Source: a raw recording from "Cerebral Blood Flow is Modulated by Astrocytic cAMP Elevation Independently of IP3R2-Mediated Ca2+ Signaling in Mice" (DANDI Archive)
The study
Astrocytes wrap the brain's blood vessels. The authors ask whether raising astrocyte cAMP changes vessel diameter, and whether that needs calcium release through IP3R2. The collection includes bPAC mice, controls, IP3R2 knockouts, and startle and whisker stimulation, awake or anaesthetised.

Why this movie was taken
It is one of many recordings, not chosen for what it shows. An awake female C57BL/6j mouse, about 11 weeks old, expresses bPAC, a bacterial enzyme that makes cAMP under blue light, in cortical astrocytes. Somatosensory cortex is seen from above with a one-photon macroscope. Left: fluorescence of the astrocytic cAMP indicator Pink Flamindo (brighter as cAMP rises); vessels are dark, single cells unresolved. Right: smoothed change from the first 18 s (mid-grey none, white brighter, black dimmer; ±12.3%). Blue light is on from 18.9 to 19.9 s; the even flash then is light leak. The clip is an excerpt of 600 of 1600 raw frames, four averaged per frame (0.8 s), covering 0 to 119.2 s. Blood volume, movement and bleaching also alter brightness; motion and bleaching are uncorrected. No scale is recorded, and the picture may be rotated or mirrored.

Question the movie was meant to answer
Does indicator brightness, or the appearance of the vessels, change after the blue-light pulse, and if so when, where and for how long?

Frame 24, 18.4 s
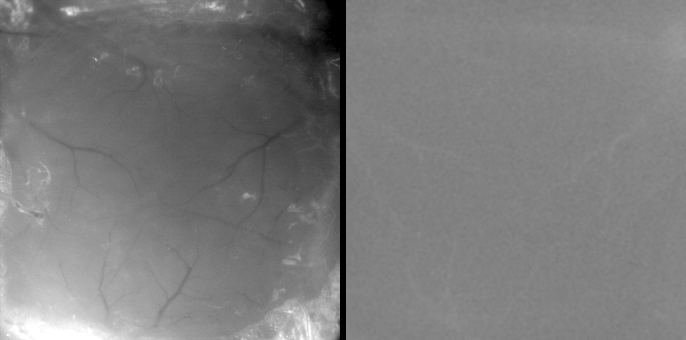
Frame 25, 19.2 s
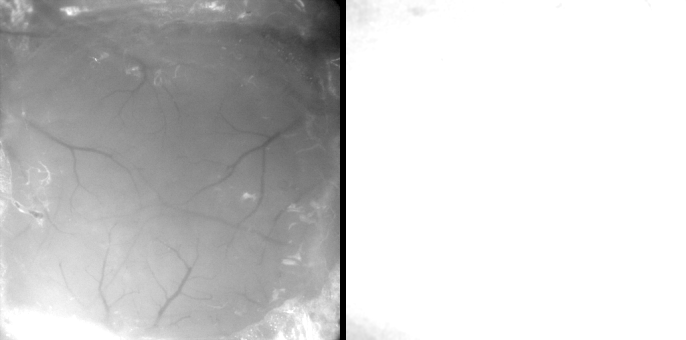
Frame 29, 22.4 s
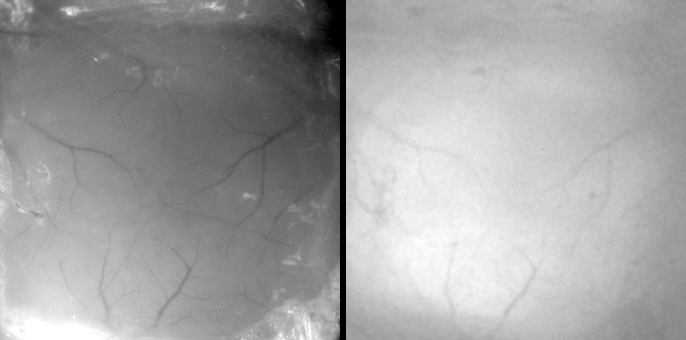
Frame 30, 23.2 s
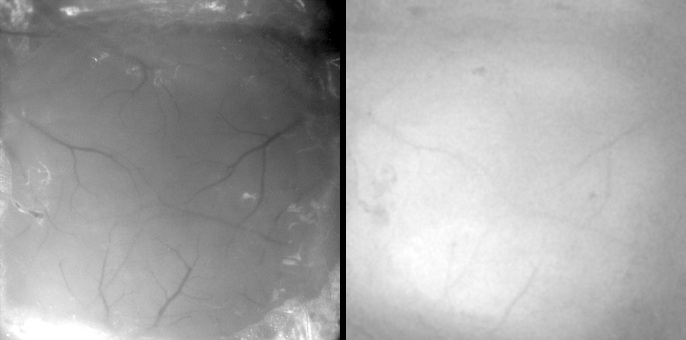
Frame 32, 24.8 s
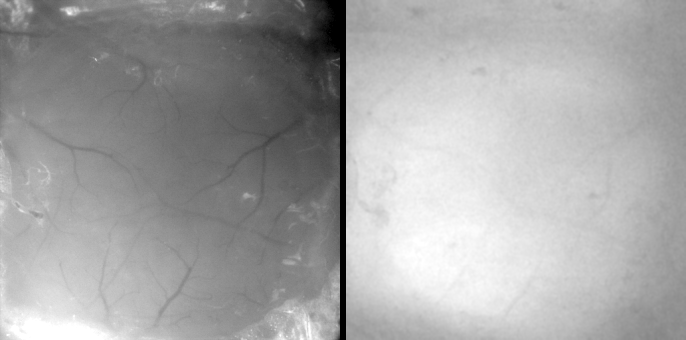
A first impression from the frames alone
Sharp surface vessels darken together about 2 to 3 s after the pulse and recover within about 5 s while tissue signal stays high. Seen: the vessel tree stands out dark at 22.4 s, is weaker at 23.2 s, and is nearly gone by 24.8 to 27.2 s, while the tissue plateau persists. Inference: if this is filling or dilation, it follows the onset and not the level of cAMP, so it would be an adapting response, or an arousal response to the visible flash. The lower vessels recover faster than the large upper ones, which could reflect different vessel types. Movement triggered by the flash remains possible.

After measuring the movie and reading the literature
Surface brain vessels briefly darken after light pulse
In this one recording of an awake mouse the surface vessels darkened together for about 3 to 5 s after a blue-light pulse without measurably widening; a smaller early darkening also follows the pulse in the one control mouse, so nothing here ties it to cAMP.

What could not be tested comes first: the files hold no behaviour, no masked flash, no repeat trial in the same clip and only one control, so the cause stays open.

An unlabelled vessel seen through labelled cortex is dark largely because blood absorbs light; if it darkens against its flanks, it probably holds more, or more strongly absorbing, blood. In this awake bPAC mouse that happened once, in the one trial filmed. The lower vessels and a left diagonal vessel were dark by 20.8-21.6 s, the upper pair darkest at 22.4 s and a mid-field vessel at 23.2 s. Depth rose 14-23% above its later level in 6 of 7 segments and returned within about 5 s while tissue stayed 8-9% bright; the lower vessels recovered faster (half-decay 0.6-1.5 s against 2.0-4.0 s). Fitted width grew in none beyond 1%, so dilation is not shown. Movement stayed within 0.04 px and debris was not sharper. Averaging four raw frames and cutting an excerpt cannot create a vessel-shaped sequence in leak-free frames, but averaging coarsens its timing to 0.8 s; the unsubtracted camera offset and the tissue's own brightening inflate percentages. The vessels were also pale just before the pulse, so part of the swing may be rebound.

Is it special? By one measure it exceeds everything later in the recording (19% against 12%); by another, which removes the slow decay, it does not (10.8% against 11.8%). By these two measures respectively, the control's early darkening at 20.8 s is ordinary, or the largest of its recording. Of the three other awake bPAC movies, two show an outstanding event, at 26.4 s after an initial paling and at 24.0 s, and one shows none. The same mouse under anaesthesia shows 2-4%. The event's map resembles the vessels' pre-pulse fluctuation pattern (r 0.49), and the mid vessel also trails by 1-2 frames in later fluctuations of both recordings of this mouse.

I infer an arousal response to the flash, or a large spontaneous fluctuation. That most awake movies have an early maximum argues against chance alone; that the control may share it, and that latency varies by over 5 s, argues against cAMP. Neither is decisive.

The source paper was not retrievable. The closest opened result is that blue light over thinned skull in awake mice transiently enlarged arterioles equally with and without an astrocytic opsin (PMC10487464); direct light-driven dilation is also known (PMC5290324). What is left as new is a vessel order in one trial. The lesson is a caution: the first seconds after a visible flash in awake mice need masked-flash controls.

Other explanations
(1) Adapting response to astrocytic cAMP onset: about 12%. For: 3 of 4 awake bPAC movies have their largest event by 26.4 s in a check, where the control does not. Against: the control does; 1 of 4 bPAC movies has none; timing varies by 4 s; almost none under anaesthesia, although anaesthesia and the leak until 22 s weaken that test. (2) Direct light-driven vasodilation without any opsin (PMC5290324): about 8%. For: acts in naive mice. Against: almost absent with the longer pulse under ketamine-xylazine; light power here not recorded. (3) Motion, defocus or residual leak: under 5%; shift at most 0.04 px at f24-36, debris not sharper at f29, vessels peak at different frames. (4) Brighter tissue beside unlabelled vessels: explains the slow raised contrast over tens of seconds and inflates the event's size (19% becomes 11% after decay fitting), but not an individual vessel sequence over 2 s.

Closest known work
Nearest: PMC10487464 (opened passages): awake mice, thinned skull over somatosensory cortex; a blue LED transiently enlarged arterioles for about 10 s in astrocyte-opsin mice (14.5%) and equally in controls (17.9%), which its authors ascribe to seeing the light and startle-related activity, while not excluding a direct light effect. Same: awake, blue light, seconds, opsin not needed. Different: Gq opsin, 3 s light, labelled plasma and diameter; here darkness changes and width does not. What is left as new: only the vessel-to-vessel order and the unlabelled readout, in one trial. PMC5290324 (opened passages): blue light dilates surface arterioles in naive mice, veins unaffected; fibre delivery. PMC11931294 (opened passages): locomotion changes haemoglobin in pial arteries and veins with different time courses; no light. PMC7481125 (opened passages): stimulus-evoked retrograde pial dilation in awake mice. PMC7556878 (search abstract only): locomotion drives arterial dilation.

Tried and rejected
An automatic ridge mask included bright debris and was replaced by hand-traced vessels. Regressing out tissue brightness failed in the control, where tissue does not follow vessel contrast (a false 60% in a leak frame). Two other baselines disagree on whether 239 and the control are outstanding; both are reported. The pattern comparison is weak: the main pattern explains only 7-16% of variance in awake movies. Motion, defocus and resolvable widening were rejected; debris sharpness in the control rests on 12 pixels and is uninformative.

